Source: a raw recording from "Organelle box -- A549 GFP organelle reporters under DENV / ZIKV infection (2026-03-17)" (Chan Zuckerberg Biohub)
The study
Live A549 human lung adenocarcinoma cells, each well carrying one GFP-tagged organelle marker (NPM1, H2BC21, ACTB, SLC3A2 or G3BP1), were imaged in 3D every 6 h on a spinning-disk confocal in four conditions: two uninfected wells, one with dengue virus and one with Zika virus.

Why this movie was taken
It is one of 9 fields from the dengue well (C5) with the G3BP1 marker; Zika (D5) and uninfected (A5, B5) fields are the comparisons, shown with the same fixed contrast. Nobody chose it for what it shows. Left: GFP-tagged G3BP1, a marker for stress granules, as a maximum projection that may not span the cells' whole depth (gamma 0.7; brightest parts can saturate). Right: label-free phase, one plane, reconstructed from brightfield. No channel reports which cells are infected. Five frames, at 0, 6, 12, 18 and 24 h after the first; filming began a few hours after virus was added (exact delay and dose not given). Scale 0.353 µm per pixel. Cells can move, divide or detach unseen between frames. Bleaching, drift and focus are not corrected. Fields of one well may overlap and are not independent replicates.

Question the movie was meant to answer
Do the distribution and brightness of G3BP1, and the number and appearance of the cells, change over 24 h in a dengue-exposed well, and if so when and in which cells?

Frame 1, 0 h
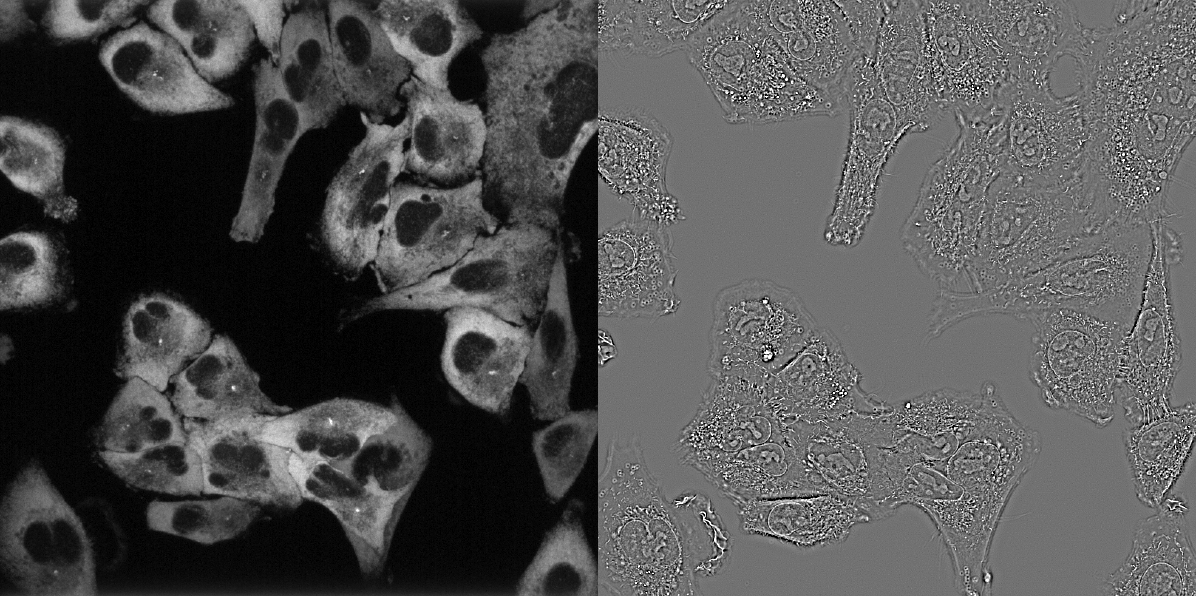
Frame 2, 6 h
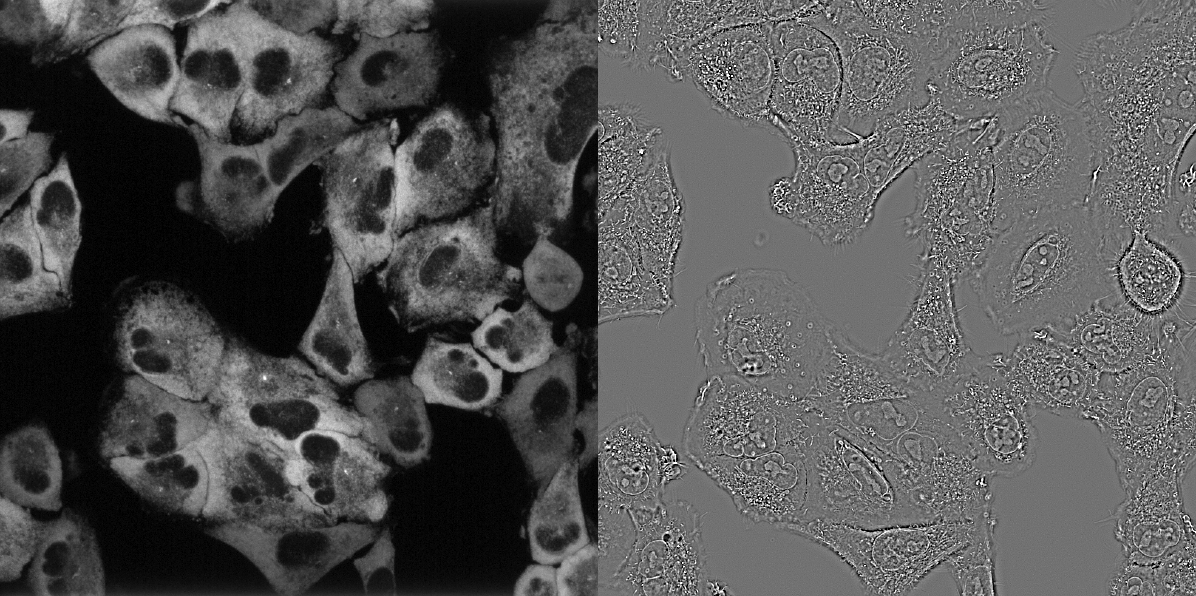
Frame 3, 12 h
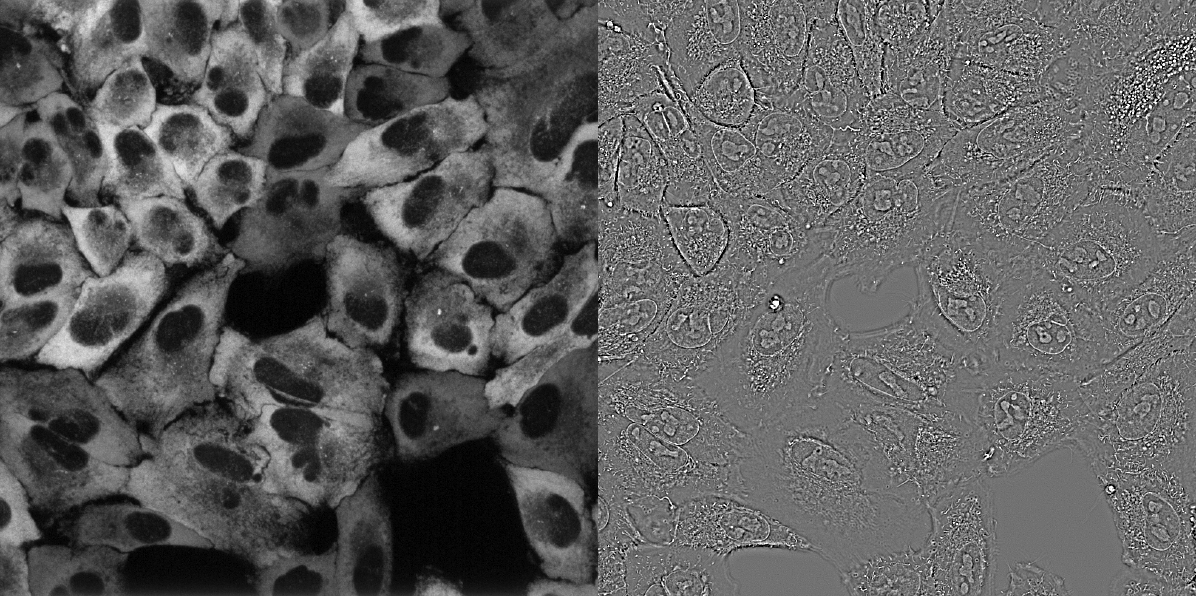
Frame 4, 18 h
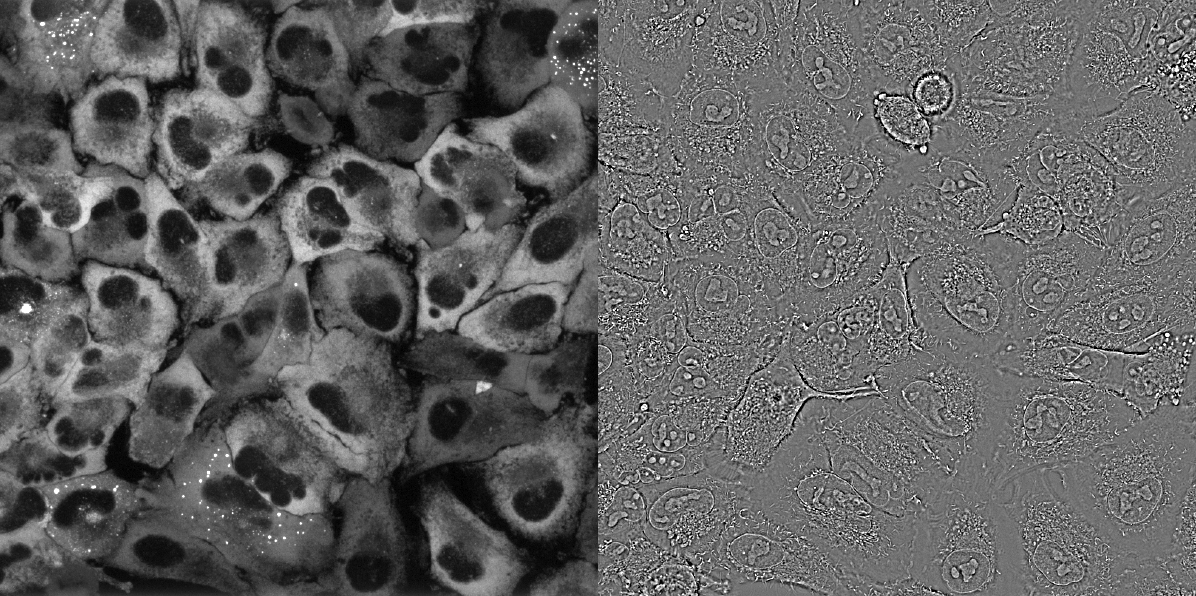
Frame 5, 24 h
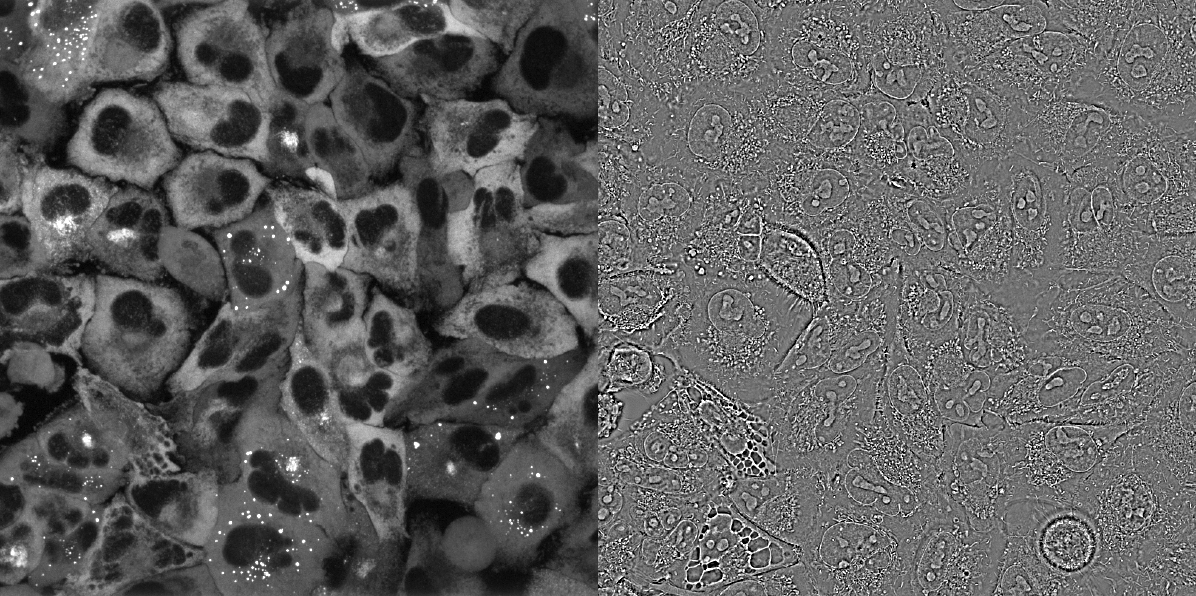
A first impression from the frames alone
Low dispersed G3BP1 may precede condensation rather than result from it. Seen: the cells reaching into the central gap are dim and smooth from 0 to 12 h, before any granules. At 18 h dim cells there carry a few weak puncta, and at 24 h a dim cell nearby has large round granules. The likely precursor of a mass-bearing cell is also dimmer than its neighbours at 18 h. Established: in simple phase separation, more G3BP1 should favour condensation, although released RNA is the usual trigger. Inference: dim cells may be flatter, express less tagged protein, or be a state more susceptible to infection or stress. Depletion into granules would then not be the main cause of the dimness noted in the summary. The lineage link across 6 h gaps is only moderate.

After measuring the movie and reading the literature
Does dim G3BP1 precede granules? Weak, unproven trend
In virus-exposed lung cells, only 2 of 15 tracked cells that formed G3BP1 granules or clumps were clearly dim six hours earlier, and many equally dim cells formed none, so dimness is at most a weak warning sign.

The tests that would settle the claim, volume-corrected G3BP1 and an infection marker, cannot be run on this movie. The test that can be run, prior brightness of cells with known fates, shows a trend in the reader's direction that is not significant with the better lineage link.

The reader proposed that cells low in dispersed G3BP1 later condense it, so that dimness precedes granules. Dim, smooth cells are indeed present before granules, and one well-tracked cell on the right was dim at 12 and 18 h (26th, 14th percentile) and bore granules at 24 h without losing dispersed signal (ratio 1.09).

The reader's main example probably fails. The central granule-bearing cell matches, by its two-lobed nucleus, a bright textured cell already in place at 18 h (78th percentile), and that cell then fell to 0.69 of its prior signal. The mass-bearing cell left of centre was at the 41st percentile.

Of 15 tracked condensing cells, 2 were clearly dim beforehand (3 with the doubtful link). In this field, 2 of 6 condensers and 4 of 14 non-condensers were clearly dim (Fisher p = 1.0). Yet condensers ran dimmer overall: median percentile 44.5 against 61, AUC 0.71, p = 0.15, and p = 0.033 with the doubtful link. Against 12 uninfected cells the 15 did not differ (medians 41 and 49, p = 0.37). The non-condensers lie mostly in the upper field and the condensers in the lower, so position may produce the trend.

Dispersed signal at onset changed by a median factor of 1.02. In these tracked cells, depletion is not the usual cause of dimness, which supports the reader's secondary inference; single cells do dim. One uninfected cell stayed dim for 12 h without granules.

The projection could produce or hide all of this. It may miss part of the cell depth, so flat, spread or out-of-focus cells look dim without holding less protein; saturation clips granules; and 6 h gaps allow lost links and unseen episodes, as two dengue_7 cells lost their granules between frames. Polygons were drawn by one unblinded observer.

The best reading (inference, about 65%) is standing variation in tag level or thickness, mostly unrelated to condensation, with a weak predisposition still possible (about 20%). The nearest work opened, PMC13497286, images G3BP1-GFP granules in other infections; in the passages read it does not test prior brightness. I found no paper that does so for dengue.

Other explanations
1. Dim cells are modestly predisposed to condense (about 20%). For: M3, M8, and the AUC of 0.71. Against: not significant with the better link; dim shares 2 of 6 and 4 of 14. Position is a confound: most non-condensers measured lie in the upper field and most condensers in the lower, so local crowding, focus or infection foci could give the trend.

2. Depletion causes dimness (about 10% as the main cause). For: single cells fall, to 0.69 (best-matched central cell), 0.86 (Zika binucleate, moderate link) and 0.61 (O3b). Against: median near 1; spreading or focus could also lower the value.

3. An earlier granule episode fell between frames. In dengue_7 two cells had granules in one frame and none in the next; one stayed dim. Against as a general cause: dim cells at 0 h and in the uninfected field. This cannot be excluded for any single tracked cell.

4. Visual contrast: granule cells look smooth beside bright textured ones. Local background of bright spots has a median percentile of 47-66 in the exposed fields, which does not suggest dim surroundings; this pooled measure has no fate information.

5. Wrong lineage for the key example: about 85% likely.

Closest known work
Nearest opened: PMC13497286 (passages), live G3BP1-GFP imaging every 10 min in coronavirus MHV and alphavirus SFV infection, with granules that form and dissolve. Same: reporter type, infection, reversibility. Differs: viruses and cells; the passages read count granules per cell and do not relate prior brightness to onset.
PMC10824102 (passages): G3BP1 condensation is concentration dependent with a threshold. Same: the expectation that more G3BP1 favours condensation. Differs: drugs and in vitro work.
PMC6613768 (abstract and passages): Zika changes distribution but not abundance of stress granule proteins; no single-cell history.
PMC10653888 (opened; only the reference list matched; abstract): eIF2α phosphorylation peaks at 24 h in dengue and Zika infection, PKR dependent.
Left as new: whether a cell's G3BP1 signal before onset predicts condensation in dengue infection. I found no paper testing it, and these data do not establish it.

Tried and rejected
Three-disk sampling: rejected because disks fell on nuclei and neighbours; replaced by polygons with jittered position, size and threshold. O4c left out (its polygon measured no clear mass; pre-onset percentile 35, post/pre 1.47); M7 left out (unclear outline). Bottom cell M9 and several cells of ambiguous fate left out of the non-condensers. Bleaching or global drift: median foreground stable at 0.18-0.19. Whole-cell integrated intensity not used, because a maximum projection is not a sum. My first version took 50 as the expected percentile; a check replaced this with measured non-condensers and uninfected cells, and the result moved towards the claim.

Needed but not possible here: volume-corrected total G3BP1, a viral antigen or infection marker, frames closer than 6 h, independent wells. Not done: blinded scoring.

